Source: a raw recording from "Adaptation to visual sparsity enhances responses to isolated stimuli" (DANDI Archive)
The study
The authors image genetically targeted neurons of the motion-vision pathways in the optic lobe of living, head-fixed flies viewing light and dark patterns, and ask how these cells adapt to stimulus sparsity, that is, whether contrast changes are rare and isolated or dense. The optic lobe is built of repeating columns; neighbouring columns serve neighbouring points of the visual field.

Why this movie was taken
It is one of many recordings across cell types and flies, not chosen for what it shows. Mi1 neurons (medulla cells of the ON, or brightening, pathway) express GCaMP6f (listed genotype +;UASGC6f;R19F01; brighter = more calcium) in a female aged 2-7 days. One two-photon plane. Top: fluorescence. Bottom: change from each pixel's clip median (grey none, white brighter, black dimmer). The clip is one minute, starting 0.5 min into a 15 min recording; clip time 0-59.69 s, 195 frames, each averaging 4 raw frames (about 0.31 s, using the stated 13 frames/s; the file also carries a conflicting rate of 3). Stimulus identity and times, scale and orientation are not recorded. Speckle is photon noise; paired black and white edges may be tissue motion; faint stripes may be stray stimulus light. Averaging and smoothing blur fast or fine changes; bleaching and motion were not further corrected.

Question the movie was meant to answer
Does calcium in Mi1 neurons change during visual stimulation, and if so where in the field, when, and together or separately?

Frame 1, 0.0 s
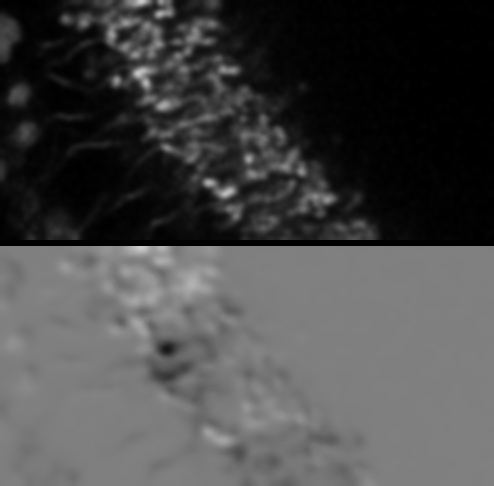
Mi1 neurons carry the brightening (ON) signal through the medulla, and here their calcium is already uneven across columns. Each column is known to contain one Mi1. Its cell body lies in the outer rind, which fits the round, dim somata on one side, and thin neurites run from there into the neuropil, where the arbors form the bright, beaded band. The band's outer and inner edges are richest in varicosities and are joined by fine processes, probably distal and deeper medulla layers of the same columnar cells.

From other work, light hyperpolarises photoreceptor-driven L1 cells, which then release less inhibitory glutamate. Mi1 depolarises, calcium enters, and its cholinergic terminals excite T4 motion detectors. GCaMP6f reports that calcium, so the experiment can ask whether neighbouring columns respond singly or together, and how sparse or dense contrast changes alter them.

At this moment, arbors at one end of the band, near the top of the field, sit above their clip median, as do a varicosity farther along the outer edge and some deeper arbors. Between them, a compact spot and a neighbouring strip sit below it. The dark spot lacks an equally strong bright partner, favouring lower calcium over tissue motion, but one frame cannot show whether the stimulus caused this pattern. The somata barely deviate.

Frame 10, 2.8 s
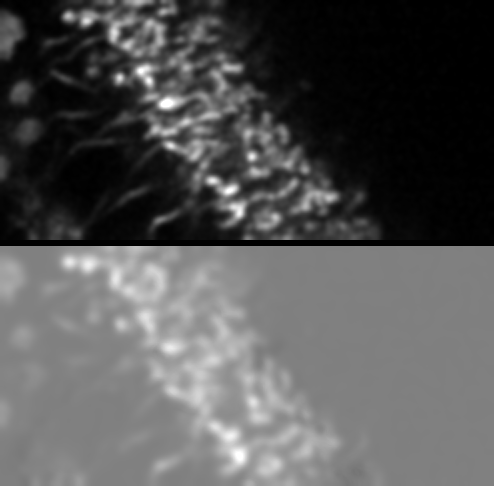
Mi1 neurons switch from local, column-scale activity to a nearly band-wide rise. By 0.6 s, calcium has climbed in a cluster of outer-edge varicosities and, more weakly, in arbors just deeper, as if one or a few neighbouring columns responded. It fades by 1.8 s, while deeper arbors toward the opposite end brighten, so separate groups take turns.

Between 2.5 and 2.8 s, most arbors across the band's depth brighten by about half, along with several somata and neurites. A broad brightening, relieving L1's inhibition of many columns together, could explain this, but the stimulus is unknown. The extreme lower, deep arbors are still at their median, an unevenness that uniform stray light would not produce. The fine paired edges seen earlier largely vanish by 2.5 s, before the surge, because the tissue had already shifted; some focus change may still contribute, since somata brighten too.

The originally dim spot is still low at 2.5 s, then joins the rise, supporting a real calcium difference there; weaker early strips were probably partly motion.

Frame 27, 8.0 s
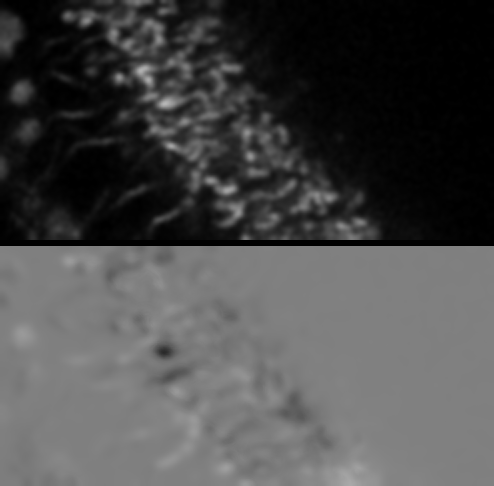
The Mi1 population brings its shared calcium rise to a peak at 3.1 s, about 80% above median on average, then lets it go and returns to local activity. The rise is clearly weaker at 3.7 s and mostly gone by 4.6 s, so the broad drive was brief. It was not fully simultaneous: the extreme lower arbors, still at median at 2.8 s, more than double by 3.1 s and overtake the top, which is already as bright as it will get. Retinotopic columns could be reached later by a moving or patterned stimulus, but that is a guess.

Afterwards, outer-edge arbors toward the top rise moderately at 5.5 and 7.1 s, then fall by 8.0 s, when the extreme lower end rises alone. One varicosity, among the brightest at 2.8 s, dips repeatedly, deepest at 8.0 s, as probably its calcium influx falls. The strip beside it dips too while the tissue has barely moved, so both dips are probably real. One soma has stayed brighter ever since the tissue shift of 2.5 s, long after the arbors fell, which favours a slight focus change over slow somatic calcium.

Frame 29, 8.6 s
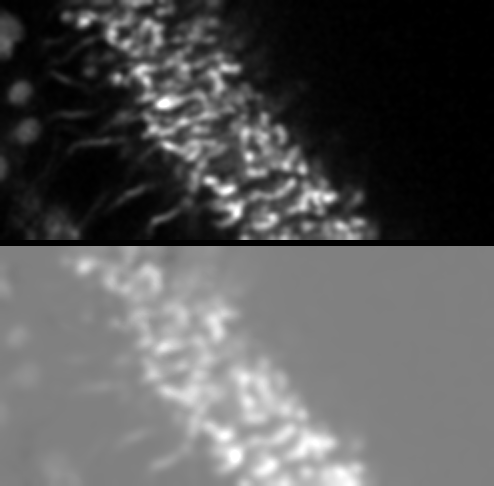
The Mi1 population passes from activity at one end to a second near-band-wide calcium rise, and this time the recruitment order is visible. The faint rise at the extreme lower end at 8.0 s now looks like the start of this event rather than separate local activity. By 8.3 s arbors across the lower half surge, while upper arbors stay near or below median; by 8.6 s the upper half has joined and the extreme lower end is already falling.

The 8.3 s boundary crosses the band obliquely, with deep arbors active farther up than outer ones. That roughly fits the expected column axis, so whole columns seem to switch on together; scan timing alone should instead give a horizontal boundary. At 2.8-3.7 s the lower end came late, so the order has reversed. A brightening edge sweeping retinotopic columns could do this, but that is a guess.

The repeatedly dipping varicosity rebounds strongly, while somata change only weakly.

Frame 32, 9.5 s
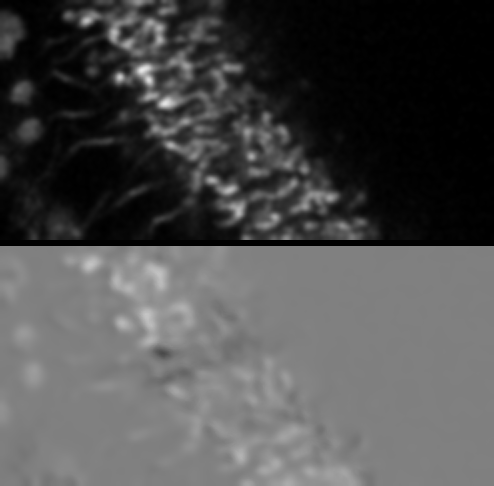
The Mi1 population ends its second shared calcium rise quickly. Arbors across the band dim clearly by 8.9 s, and most sit near their clip median by 9.5 s. So brief a decline suggests that calcium entry has largely stopped and the remainder is being buffered and pumped out, blurred by GCaMP6f's own decay. Lower-end arbors, recruited first, still stand out at 9.2 s, so the fall does not simply repeat the order of the rise. Their stronger response may take longer to clear, or they may be driven longer.

At 9.5 s a few upper outer-edge arbors brighten anew after sitting near or below median at 9.2 s, probably renewed activity in one or a few neighbouring columns. One soma gained calcium with the event, by about a quarter, and another was already bright beforehand and did not change with it, so only the first can be read as a somatic response.

The dark spot returns beside the repeatedly dipping varicosity; somata and varicosity have shifted slightly together, so displacement explains part of this dip.

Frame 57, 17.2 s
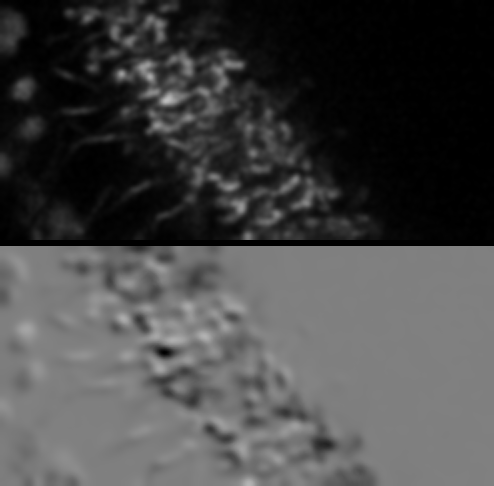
The Mi1 population passes through a patchy lull, a third shared calcium rise, and then a low. Upper outer-edge arbors stay slightly raised at 10.8 s while deeper and lower arbors fall below median, and by 12.0 s most of the band is quiet. Calcium then rises in outer arbors below the top at 13.5 s and along more of the upper outer edge, and in the uppermost soma, at 14.8 s. At 15.1 s most of the band surges, on average nearly 40% above median and strongest from mid-band down. The extreme lower, deep arbors peak only at 15.4 s, when the rest has already lost about half its excess, and the event is nearly over by 15.7 s. This upper-to-lower order resembles the first rise. A brightening crossing the retinotopic columns could cause it, but that is a guess.

By 17.2 s most arbors lie below median, with a block in the upper middle the least affected; separate columns may still be receiving different contrast. Somata, neurites and arbors have meanwhile shifted together by about a third of a small soma's width, giving strong paired edges, and a slight focus change may deepen the low. The varicosity dims almost in place at 12.0 s, probably from lower calcium, whereas at 17.2 s displacement exaggerates its dip.

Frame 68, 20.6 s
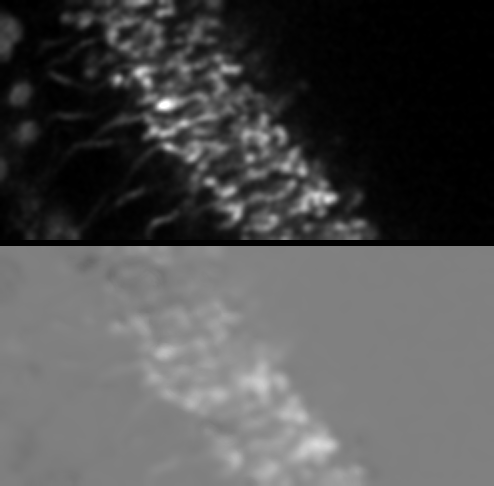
The Mi1 population stays low and then enters a fourth shared calcium rise, which starts at the lower end. The upper-middle block that was least dim at 17.2 s loses its upper part by 18.5-19.1 s, and from about 17.5 to 20.0 s the band averages some 30% below median. The paired edges have largely gone by 20.0 s, so this probably reflects low calcium, including in the repeatedly dipping varicosity, although a slight focus change may have deepened the earlier part.

At 20.3 s only the extreme lower end and nearby deep arbors have risen, while the upper half is still well below median. By 20.6 s most arbors have brightened, strongest in the lower half, and the top has only regained its median. The order matches the lower-first recruitment at 8.3 s, and a brightening reaching those columns first could explain it, though that is a guess. Somata hardly change, which argues against focus change here and fits weaker or slower somatic calcium.

The tissue settled back just before this rise, as before the first; fly movement might accompany both, but that is a guess.

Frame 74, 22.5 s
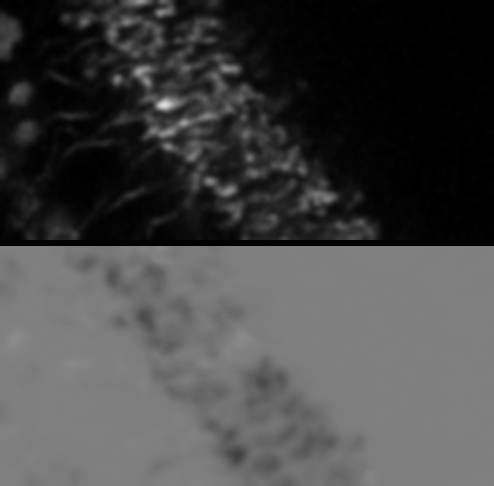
The Mi1 population ends its fourth shared calcium rise and swings into a band-wide low. The rise completes its sequence: at 20.9 s the lower half is already fading as outer-edge arbors at the top, near median at 20.6 s, brighten. This strengthens the lower-first reading, as in the second rise, and fits a brightening that reaches neighbouring columns in turn, though that remains a guess. The uppermost soma, next to the top arbors, also peaks late, at 21.2 s, as if its calcium followed the columns at its own end of the band.

The repeatedly dipping varicosity and the outer arbors just below it outlast the others, staying raised through 21.5 s and fading from 21.8 s. One or a few columns may be driven longer. Paired edges at 21.2 s show some displacement, but they are too brief to explain this persistence.

By 22.5 s nearly all arbors sit below median, by about a quarter, without bright partners, so calcium is probably low, as at 20.0 s. Darkening would do this by depolarising L1, whose glutamate inhibits Mi1; a rebound below baseline after activation is also possible.

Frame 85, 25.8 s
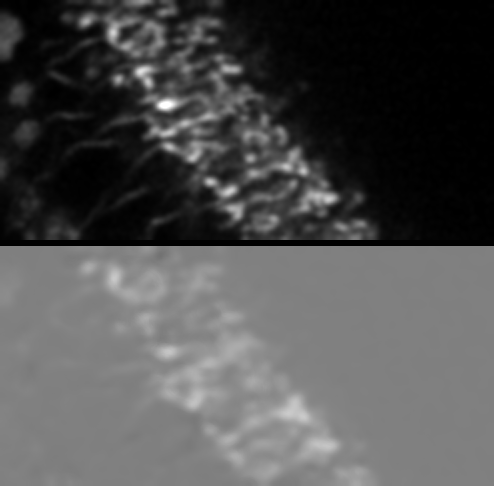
The Mi1 population climbs out of its band-wide low slowly, over about two seconds, unlike the abrupt shared rises before it. The low breaks up first: at 23.1-23.4 s a small group of mid-band and lower outer arbors brightens briefly while upper and deep arbors stay dim, as if one or a few columns responded. By 24.0 s the extreme lower, deep arbors are rising, and at 24.6 s deep arbors near the top join them, with the middle still below median. Recruitment thus starts near both ends, which a single lower-to-upper sweep does not readily explain.

By 25.2 s calcium is raised mainly in deep arbors and along oblique, column-like strands, while several mid-band outer varicosities brighten clearly only by 25.8 s, when the band averages about a quarter above median. Mi1's deep compartment may gain calcium sooner, or the outer varicosities may recover later; the oblique boundary at 8.3 s may therefore partly reflect depth, not only whole columns. A gradual brightening of the scene or many local contrasts summing could produce so slow a climb, but that is a guess. Slight displacement around 23.7-24.0 s may blur the onset, but most somata barely change, arguing against focus drift.

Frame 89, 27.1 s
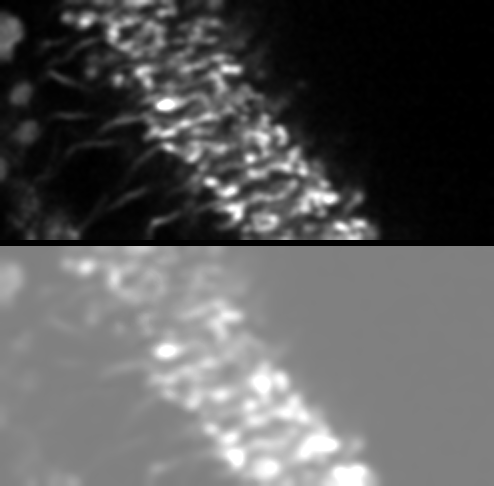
The Mi1 population lets its slow climb fade only slightly, then launches a fifth abrupt shared rise. By 26.2-26.5 s arbors have dimmed a little across the band and remain about a fifth above median, so the new influx probably adds to residual calcium.

The new rise starts unevenly. At 26.8 s outer varicosities lead, especially one at the top and the repeatedly dipping one, while the extreme lower, deep arbors sit near median. Within the next 0.3 s those deep arbors become the brightest, more than doubling, and deep arbors up to mid-band surge too, as the top stays only moderately raised. This outer-before-deep order weakens my suggestion that Mi1's deep compartment generally gains calcium sooner; differently timed input to separate columns is at least as likely, and the lower end again comes last, as in the first and third rises.

The uppermost soma brightens by about two thirds at 26.8 s, together with the top varicosity and ahead of the lower arbors, while the tissue hardly moves. That favours a real somatic calcium rise, in step with the columns at its end of the band, over a focus change.

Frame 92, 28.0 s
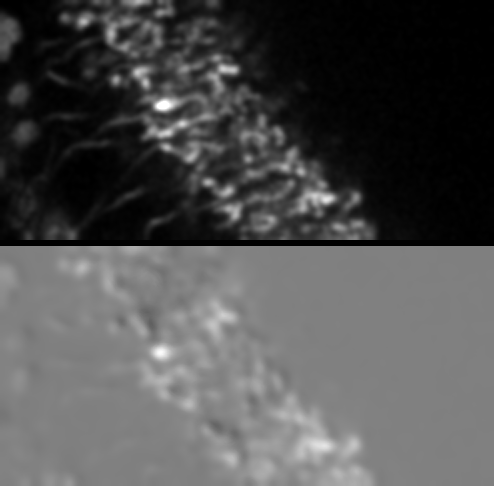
The Mi1 population ends its fifth shared rise within about a second, but unevenly. Calcium drops steeply across most of the band at 27.4 and 27.7 s, as influx probably slows and clearance takes over. The extreme lower, deep arbors, the last to surge, stay very bright at 27.4 s before falling. A mid-band deep cluster that was as bright at 27.1 s has lost most of its rise by 28.0 s, while a deep group higher up keeps a larger part.

The repeatedly dipping varicosity and the outer arbors just below it again outlast their neighbours, as after the fourth rise. This recurrence suggests longer drive or slower clearance in one or a few columns, though a bright structure also gives larger absolute changes and this one reaches the top of the display range.

The uppermost soma fades in parallel with the arbors and is down to about a quarter above median by 28.0 s, so somatic calcium clears here about as fast as that in the arbors. Tissue shifts slightly toward the somata by 28.0 s, so the new paired edges are probably motion, but the varicosity's excess has no equally strong dark partner.

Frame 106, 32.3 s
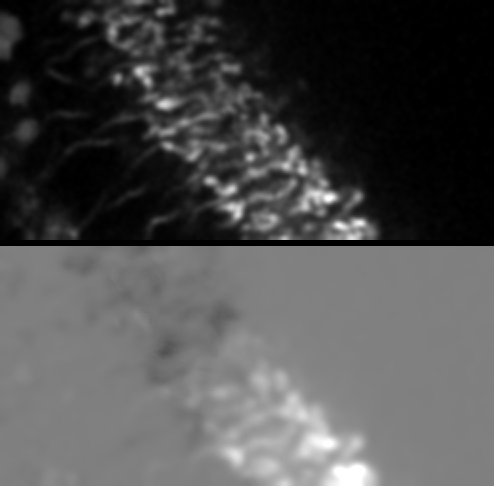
The Mi1 population settles into local activity that moves up the band, then the lower half begins a sixth large calcium rise. The fifth rise is nearly gone by 28.6 s. At 29.5 s outer arbors just below the repeatedly dipping varicosity are raised while the top is low. By 30.2 s arbors above it brighten at both outer and deep levels, suggesting neighbouring columns, and by 31.7 s activity lies mainly toward the top as the varicosity dims. A feature crossing visual space could do this, but that is a guess.

By 32.3 s the lower half surges across its depth, strongest at the extreme lower end, which was below median at 31.7 s, while upper arbors stay low. The oblique boundary resembles that at 8.3 s, strengthening whole-column, lower-first recruitment for some rises. Somata barely change and paired edges are scarce, favouring calcium entry over motion.

The partial re-brightening below the varicosity at 29.5 s favours renewed drive over slow clearance there, though slight displacement may contribute.

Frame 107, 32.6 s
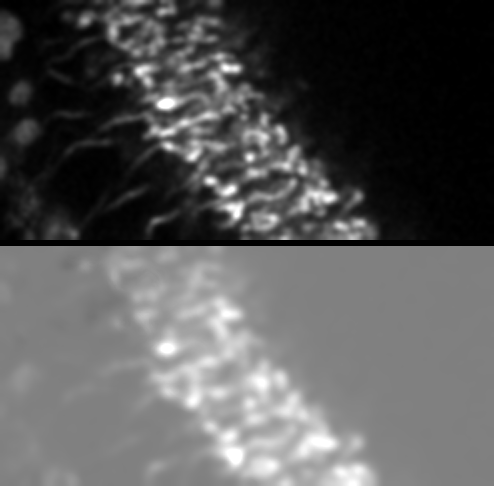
The Mi1 population completes its sixth shared calcium rise as the upper half joins about 0.3 s after the lower half. The repeatedly dipping varicosity jumps from below median to among the strongest increases, and deep arbors above mid-band, also low at 32.3 s, brighten strongly. The top rises only moderately. The extreme lower, deep arbors, recruited first, are already dimming while lower outer varicosities are still gaining calcium, so activation and decline both begin at that end.

This closely repeats the lower-first order at 8.3-8.6 s and 20.3-20.9 s. A brightening edge reaching retinotopic columns in turn would explain it, with each column's L1 releasing Mi1 from inhibition, but that remains a guess. The six abrupt rises so far have followed one another every 5.5 or 6.5 s, with the lower end alternately last and first, so each order returns after 12 s. Such a beat makes a repeating stimulus likely.

Several neurites brighten weakly while somata barely change and few paired edges appear, favouring calcium entry over tissue motion.

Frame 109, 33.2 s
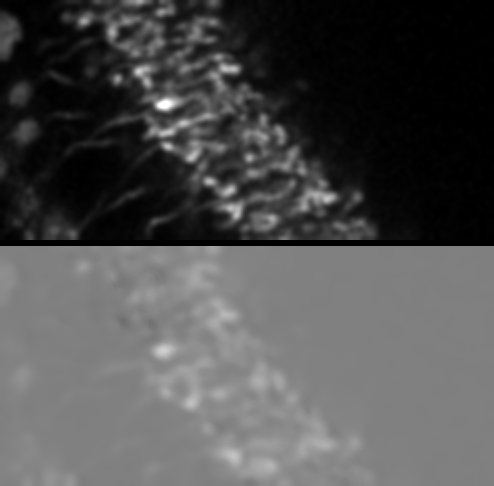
The Mi1 population ends its sixth shared calcium rise within about 0.6 s of the upper half joining. Most arbors lose much of their excess by 32.9 s and lie only about a fifth above median by 33.2 s, as calcium entry probably slows and clearance takes over, a fall blurred by GCaMP6f's own decay. In other work Mi1 calcium peaks at light onset and decays to a plateau within 2 s even though the light stays on (PMC6845231), so the drive could fade even under maintained brightness.

The extreme lower, deep arbors, first to surge, reach near median by 33.2 s, while lower outer arbors, upper deep arbors and the repeatedly dipping varicosity keep part of their rise. The fall thus follows the recruitment order more closely here than at 9.2 s, when lower arbors lingered. The varicosity and outer arbors just below it persist as after the fourth and fifth rises, but both are fading.

The uppermost soma peaks at 32.9 s, one step after the arbors and about a fifth above median, again in keeping with late activation at its end of the band.

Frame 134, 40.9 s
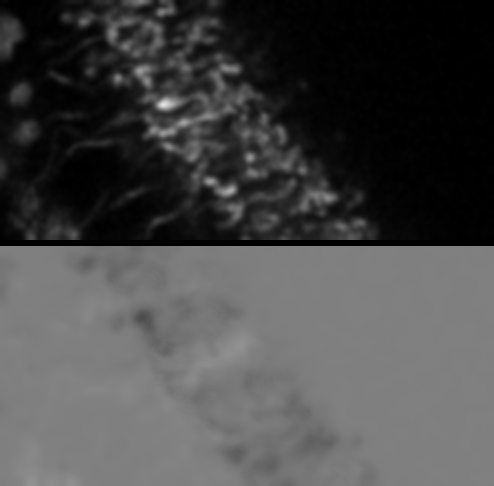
The Mi1 population drops from its sixth shared rise into local activity, then produces a weaker seventh. At 34.5 s the repeatedly dipping varicosity and deep arbors at its level are still slightly raised while much of the lower half is below median. By 35.7 s that upper-middle block has itself gone low through the band's depth, as outer arbors just above it brighten; the low deepens at 36.9 s while the top rises. Local light and dark contrasts could produce this mosaic, through L1's relief or inhibition of Mi1; the antagonistic surrounds known for Mi1 may sharpen it.

At 38.8 s upper deep arbors and the uppermost soma begin to gain calcium, and at 39.1 s most of the band surges to about a third above median, strongest in deep arbors of the upper and middle levels. The extreme lower, deep arbors peak last, at 39.4 s, while the outer arbors nearest the top barely take part. The event is nearly over by 40.0 s. It comes 6.5 s after the sixth rise, with the lower end last, and so keeps the alternating beat; its weaker, more selective pattern suggests a different stimulus phase, but that is a guess.

By 40.9 s most arbors are low except for a faint oblique strand, perhaps one or a few columns.

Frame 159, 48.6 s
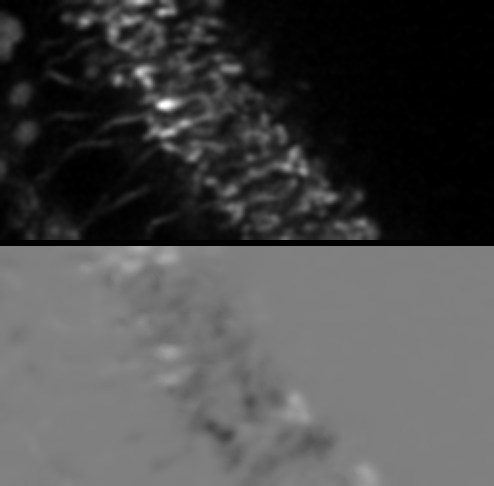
The Mi1 population alternates local activity with an eighth shared calcium rise. Two neighbouring lower outer varicosities begin gaining calcium at 42.2 s and jump at 42.8 s together with a deeper cluster opposite them, while arbors on either side lie below median. Activity spanning the band's depth between low neighbours fits one or a few columns excited by a small bright feature, with the surround suppressed, but that is a guess. By 48.6 s the same outer pair is about a third below median, dimming in place, so its calcium probably really reversed.

At 44.3 s arbors at the extreme lower end and in the lower half rise, with a small patch at the top. By 44.6 s most of the band from the upper middle down is raised. At 44.9 s the lower half has already fallen while the top peaks and the uppermost soma brightens by about a third, with hardly any tissue displacement, so somatic calcium probably rises too. Arbors just below the top hardly take part. This lower-to-top order repeats the fourth rise, 24 s earlier.

By 46.2 s upper arbors have fallen low while a few deep mid-band ones stay near median, and at 47.4 s a lower-half deep cluster stands out. Differently timed columns, or Mi1's outer and deep compartments, could explain this split. By 48.6 s small groups at the top, around the varicosity and at the extreme lower end are active.

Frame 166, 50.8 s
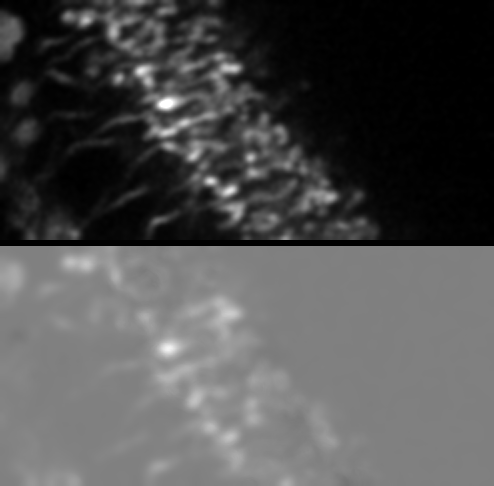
Mi1 neurons move from a mostly low, patchy state into a ninth shared calcium rise. Deep arbors of the lower half are faintly raised at 48.9-49.2 s. By 50.2 s a block at the top is low while deep arbors just below it rise, a sharp split that suggests neighbouring columns receiving opposite contrast; slight displacement at 49.8 s cannot readily explain it.

Within about 0.3 s of 50.5 s, most arbors gain calcium. The repeatedly dipping varicosity is strongest, and the lower outer varicosities recover from their low, while the extreme lower, deep arbors stay near median.

This resembles the onset at 26.8 s, 24 s earlier, and comes about 6.5 s after the eighth rise, supporting the suspected repeating stimulus. The slow climb before 26.8 s has no counterpart at 49.2-49.8 s, so it was probably not part of that repeat. The uppermost soma brightens by nearly half, as it did at 26.8 s, while the tissue moves very little, so calcium rising in the soma together with the columns at its end explains it better than focus drift or recurrent movement.

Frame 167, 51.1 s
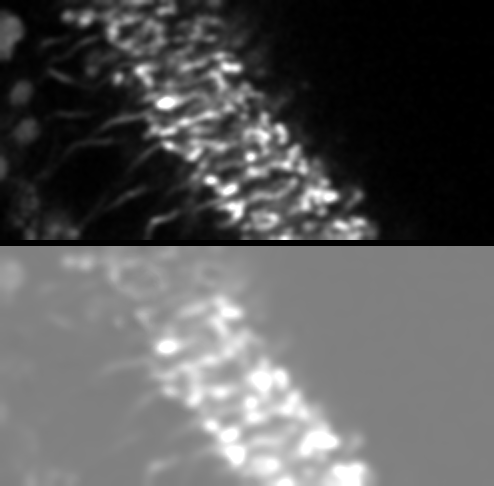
Mi1 neurons complete their ninth shared calcium rise as the deep arbors from mid-band down surge within about 0.3 s. The extreme lower, deep arbors go from near median to among the strongest increases. Lower outer arbors and the repeatedly dipping varicosity gain further, while the brightest outer arbors at the top, already raised at 50.8 s, fade slightly.

This closely repeats the 26.8-27.1 s sequence, again 24 s later, and strengthens the case for a repeating stimulus that drives the same columns in the same order. Deep arbors may simply lag outer ones within each Mi1. But the column-like strands slant, so the outer arbors belonging to the lowest deep ones probably lie beyond the field. Late recruitment there could therefore reflect columns reached last, as by a brightening edge moving down the band, though that remains a guess.

The uppermost soma dims slightly while the arbors surge, so focus change cannot readily explain this phase; rapid calcium entry can.

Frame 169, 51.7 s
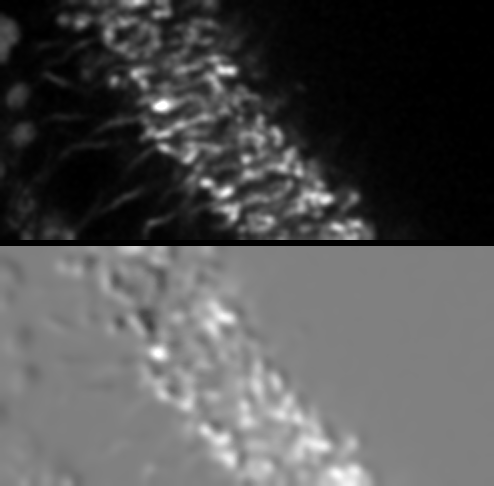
Mi1 neurons end their ninth shared calcium rise quickly, in the same uneven way as the fifth, 24 s earlier. Arbors across the band lose part of their excess by 51.4 s and about half by 51.7 s, as calcium entry probably slows while buffering and pumping continue. The extreme lower, deep arbors, last to surge, are at their strongest at 51.4 s and remain clearly raised. The mid-band deep cluster falls, but a deep group higher up and the repeatedly dipping varicosity keep part of their rise. Since the decline repeats as well as the rise, a repeating stimulus becomes more likely, with timing set by each column's input.

By 51.7 s somata, neurites and arbors have shifted together toward the soma side, as they did near 28.0 s but farther, so the new paired edges and the dark spot above the varicosity are probably largely motion. The recurring shift could reflect the fly moving in response to the stimulus, but that is a guess. It cannot explain the band-wide fall, which remains once the shift is allowed for.

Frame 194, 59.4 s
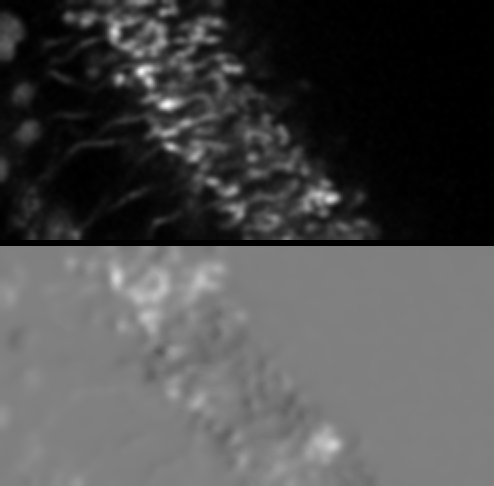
Mi1 neurons let the ninth rise decay, regain calcium moderately, then produce a tenth near-band-wide rise. By 52.9 s most arbors are near median. By 54.2 s the repeatedly dipping varicosity, deep arbors at its level and the lower end gain calcium again, and by 55.4-56.0 s most of the band sits about a fifth above median. At 56.3 s the lower half surges, with the extreme lower end more than doubling, while the top stays at median. At 56.6 s the upper half joins and the extreme lower end is already dimming; the uppermost soma follows at 56.9 s.

This repeats the lower-first order of 8.3 and 32.3 s, with nearly the same boundary across the band. Ten abrupt rises have now come every 5.5 or 6.5 s, alternately lower-last and lower-first, with two strong ones followed by two weak ones every 24 s. That regularity makes a repeating stimulus, perhaps edges sweeping the columns in different directions, the likeliest explanation.

By 59.4 s the upper-middle is low, mainly in its deep part, while top arbors and a lower deep cluster stay raised, suggesting opposite local contrasts. Tissue has shifted away from the somata, explaining the varicosity's paired edges but not these broad groups.

